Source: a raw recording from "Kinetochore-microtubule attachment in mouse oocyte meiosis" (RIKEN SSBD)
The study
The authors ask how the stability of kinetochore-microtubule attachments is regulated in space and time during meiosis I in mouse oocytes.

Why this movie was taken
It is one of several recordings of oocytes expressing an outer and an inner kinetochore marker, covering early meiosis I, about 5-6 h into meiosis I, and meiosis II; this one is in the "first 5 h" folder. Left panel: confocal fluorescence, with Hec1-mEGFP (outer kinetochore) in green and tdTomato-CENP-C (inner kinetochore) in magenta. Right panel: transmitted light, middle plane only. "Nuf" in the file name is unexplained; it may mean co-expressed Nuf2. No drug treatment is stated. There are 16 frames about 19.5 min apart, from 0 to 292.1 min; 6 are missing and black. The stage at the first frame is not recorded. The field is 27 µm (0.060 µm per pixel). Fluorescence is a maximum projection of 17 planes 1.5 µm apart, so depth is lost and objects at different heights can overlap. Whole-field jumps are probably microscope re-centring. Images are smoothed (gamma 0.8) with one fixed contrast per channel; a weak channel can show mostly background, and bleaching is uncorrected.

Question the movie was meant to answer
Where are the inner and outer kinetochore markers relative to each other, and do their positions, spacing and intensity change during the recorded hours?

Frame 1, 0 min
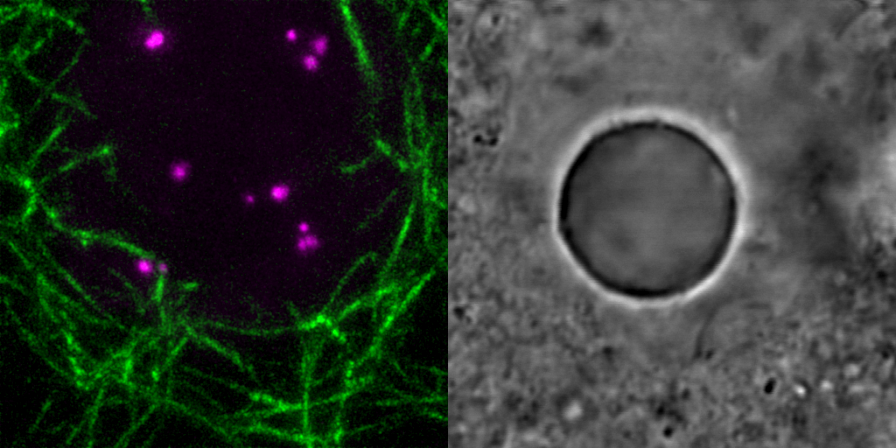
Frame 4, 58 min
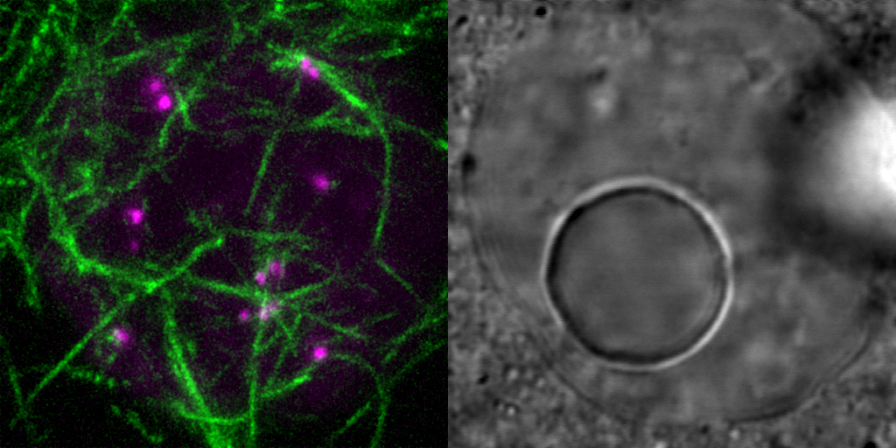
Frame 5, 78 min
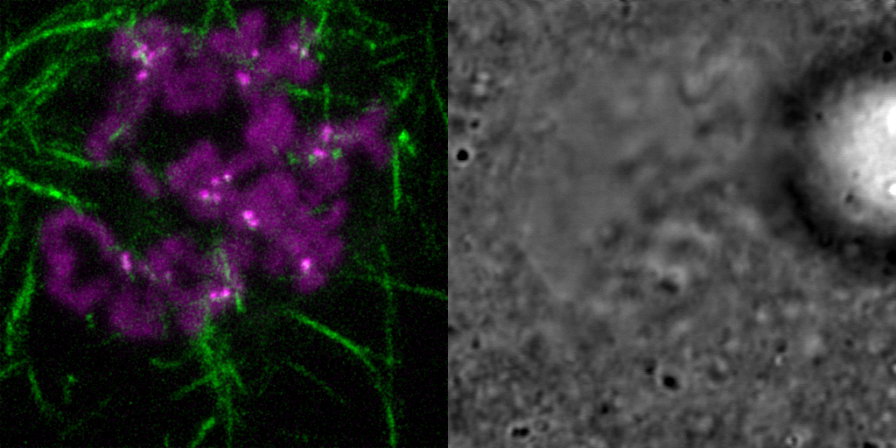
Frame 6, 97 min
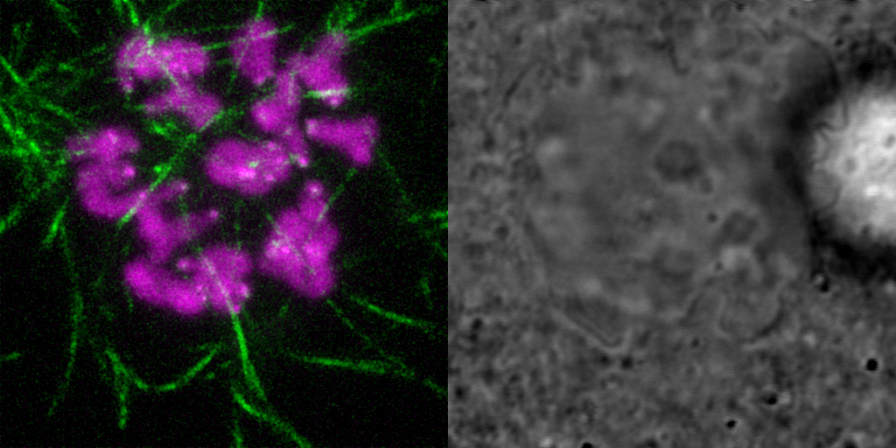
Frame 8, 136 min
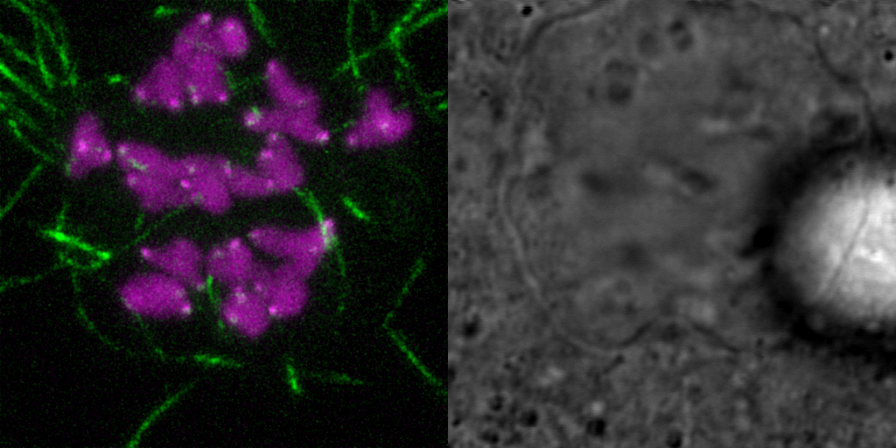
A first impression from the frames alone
Hec1 coats cytoplasmic filaments brightly but barely marks the region where the spindle forms. Seen: long bright Hec1 filaments at 0-175 min, few at 253, several at 273 and none obvious at 292 min, while the presumed spindle region carries only a faint haze. A general microtubule-lattice binder should mark a dense spindle most strongly, so the contrast is paradoxical. Inference: Hec1 may be kept off the lattice near chromosomes by kinase activity, cytoplasmic microtubules may lose tubulin to the spindle, or the filaments may be a special microtubule subset or even Hec1-rich polymers. Focus shift could explain some losses of filaments but not the weak spindle signal.

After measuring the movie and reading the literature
Tagged Hec1 brightly marks cytoplasmic fibres, faintly the spindle
In four of four mouse egg cells made to carry fluorescent Hec1, the protein coats long fibres in the cytoplasm that almost all disappear over about four to five hours, while the area where the spindle forms shows only an even glow several times dimmer; what the fibres are and why they vanish was not tested.

No tubulin label, drug, dose series, phospho-mutant or raw stack exists here. Cause, fibre identity and spindle microtubule density are therefore untested.

What is seen. Before the nuclear envelope breaks down, the main oocyte holds a dense basket of fibres carrying Hec1-mEGFP around a nucleus that excludes it. Traced length falls from 502 µm at 58 min to 241 at 78 min, as the nucleus disappears, and to 7 at 292 min. Four of four oocytes end near zero, though L18 first climbs from 51 to 119 µm. Kinetochore Hec1 fades in none of the four, so bleaching or focus does not explain it. Synthetic fibres added to late spindle haze were recovered 93-98% at brightness 0.12 but at most 5% at 0.05: bright fibres are absent from the late spindle, while faint ones would be missed.

The spindle region is not blank. An even haze spreads beyond the chromosomes at about 0.04, against about 0.2 for fibres and 0.14 for isolated ones. At 5-6 h and in meiosis II it is spindle-shaped. Maximum projection favours thin bright objects and probably exaggerates the contrast. Some haze may be soluble protein, since magenta shows a weak excess in most late frames.

Does Hec1 avoid chromosomes? Partly, and more than I first judged. With kinetochores masked, fibres are sparser inside the chromosome hull in 28 of 31 frames. But they are dimmer inside in only 13 of 25, distant fibres vanish too, and the 5-6 h spindle has bright streaks. Sparse coverage may mean displaced fibres rather than a kinase effect; that was not tested.

Does Hec1 or tubulin move to the spindle? Haze changes little net in main and L18, rises slightly in L25 and about 55% in L19. That is no consistent transfer, but L19 speaks for it. Brightening of the remaining fibres, as bundling would give, appears in L18 and, by one of two measures, in L25 and L19; main does not show it.

Best account (about 60%): excess Hec1 decorates cytoplasmic microtubules, and these decorated fibres are lost through the field during M phase, by microtubule loss, weaker binding or both.

Known background. Ndc80 lattice binding weakened by tail phosphorylation is established (PMC7054225). The nearest opened paper, PMC7253481, uses similar reporters, with Nuf2 in one case, and the passages read do not mention fibres. The source paper could not be opened. What remains is a repeatable, probably ordinary reporter pattern: early cytoplasmic signal with this marker should not be read as kinetochore signal.

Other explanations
1. Hec1 kept off the lattice near chromosomes by kinases (about 20% as main cause; raised after). For: fibres sparser inside the chromosome hull in 28/31 frames, and tail phosphorylation lowers affinity (PMC7054225). Against: the fibres that are inside are not consistently dimmer (13/25), fibres over 3 µm away vanish too, in 4/4; L13 has bright streaks in the spindle. Sparse fibres could equally be pushed aside by the spindle. Needed test (Aurora inhibition or phospho-mutant): cannot be run.
2. Cytoplasmic microtubules lost, tubulin going to the spindle (30-40%, part of main account). For: length falls far more than fibre brightness; L19 haze rises about 55%, L25 slightly. Against: little net haze change in main and L18. Needs tubulin label.
3. Haze partly soluble Hec1 in an organelle-poor zone (30-40% as contributor). For: even texture; magenta also about 1.6-2.5 times higher in chromosome-free spindle in most late frames (0.006-0.013 vs 0.003-0.007), though not at main 175 min (0.0075 vs 0.0113) and only 1.2 times at main 273 min. Against: faint streaks in L13.
4. Stable bundles or a special microtubule subset (25%, compatible). For: curved, hooked, thick fibres. Against: brightening is absent in main.
5. Hec1-rich polymer without tubulin (5%): untested.
6. Focus, bleaching, display (under 5% for fibre loss): kinetochores do not fade in 4/4.
7. Projection: a single brightest plane favours thin bright fibres over a thick diffuse spindle, so it probably exaggerates the contrast (likely contributor; size unknown).

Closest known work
Nearest: PMC7253481 (opened). Same laboratory; mouse oocytes with Ndc80-mEGFP, or Ndc80-sfGFP with Nuf2, and tdTomato-CENP-C. The passages read concern kinetochores and Prc1 and do not mention cytoplasmic fibres. Left as new: the measured time course of fibre loss against a dim spindle haze, in 4 oocytes.
PMC7054225 (opened): review; Ndc80 complexes bind the microtubule lattice cooperatively, and tail phosphorylation lowers affinity and clustering. Gives the ordinary mechanism; not this oocyte pattern.
PMC12056248 (opened): HEC1-GFP in mouse oocytes with Ser69 mutants; no fibre pattern in passages read.
PMC3659288 (opened): Hec1 at M-phase entry in mouse oocytes; none in passages read.
PMC3030568 (opened): EGFP-Hec1 in human cells, faulty attachments; none in passages read.
PMC10041653 (opened): Aurora A-TPX2 phosphorylates NDC80 at attached kinetochores; different system.
PMC5770598 (opened): compound stabilising mitotic and interphase microtubules; not Hec1 coating.
All were read in passages, not in full.

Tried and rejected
Inside/outside by haze contour: discarded, the contour wraps bright fibres. First kinetochore-hull comparison: superseded by a check, because kinetochores counted as fibre inflated the inside density; it had led me to underrate the exclusion near chromosomes. A check limits: masking kinetochores removes some inside area, chromatin peaks contaminate the earliest hulls, fibres above or below chromosomes count as inside, and the frames of one oocyte are not independent. The ridge threshold sets a floor under fibre brightness, so constancy of the median is weak evidence.
Spindle-to-cytoplasm ratio: abandoned, outside pixels are clipped to zero (28-45% in the late frames of the 0-5 h movies). Integrated Hec1 on fibres versus spindle: not computable from maximum projections.
Searches 15, 18, 28, 29 gave no direct match; a last one was refused, so the literature check is incomplete.

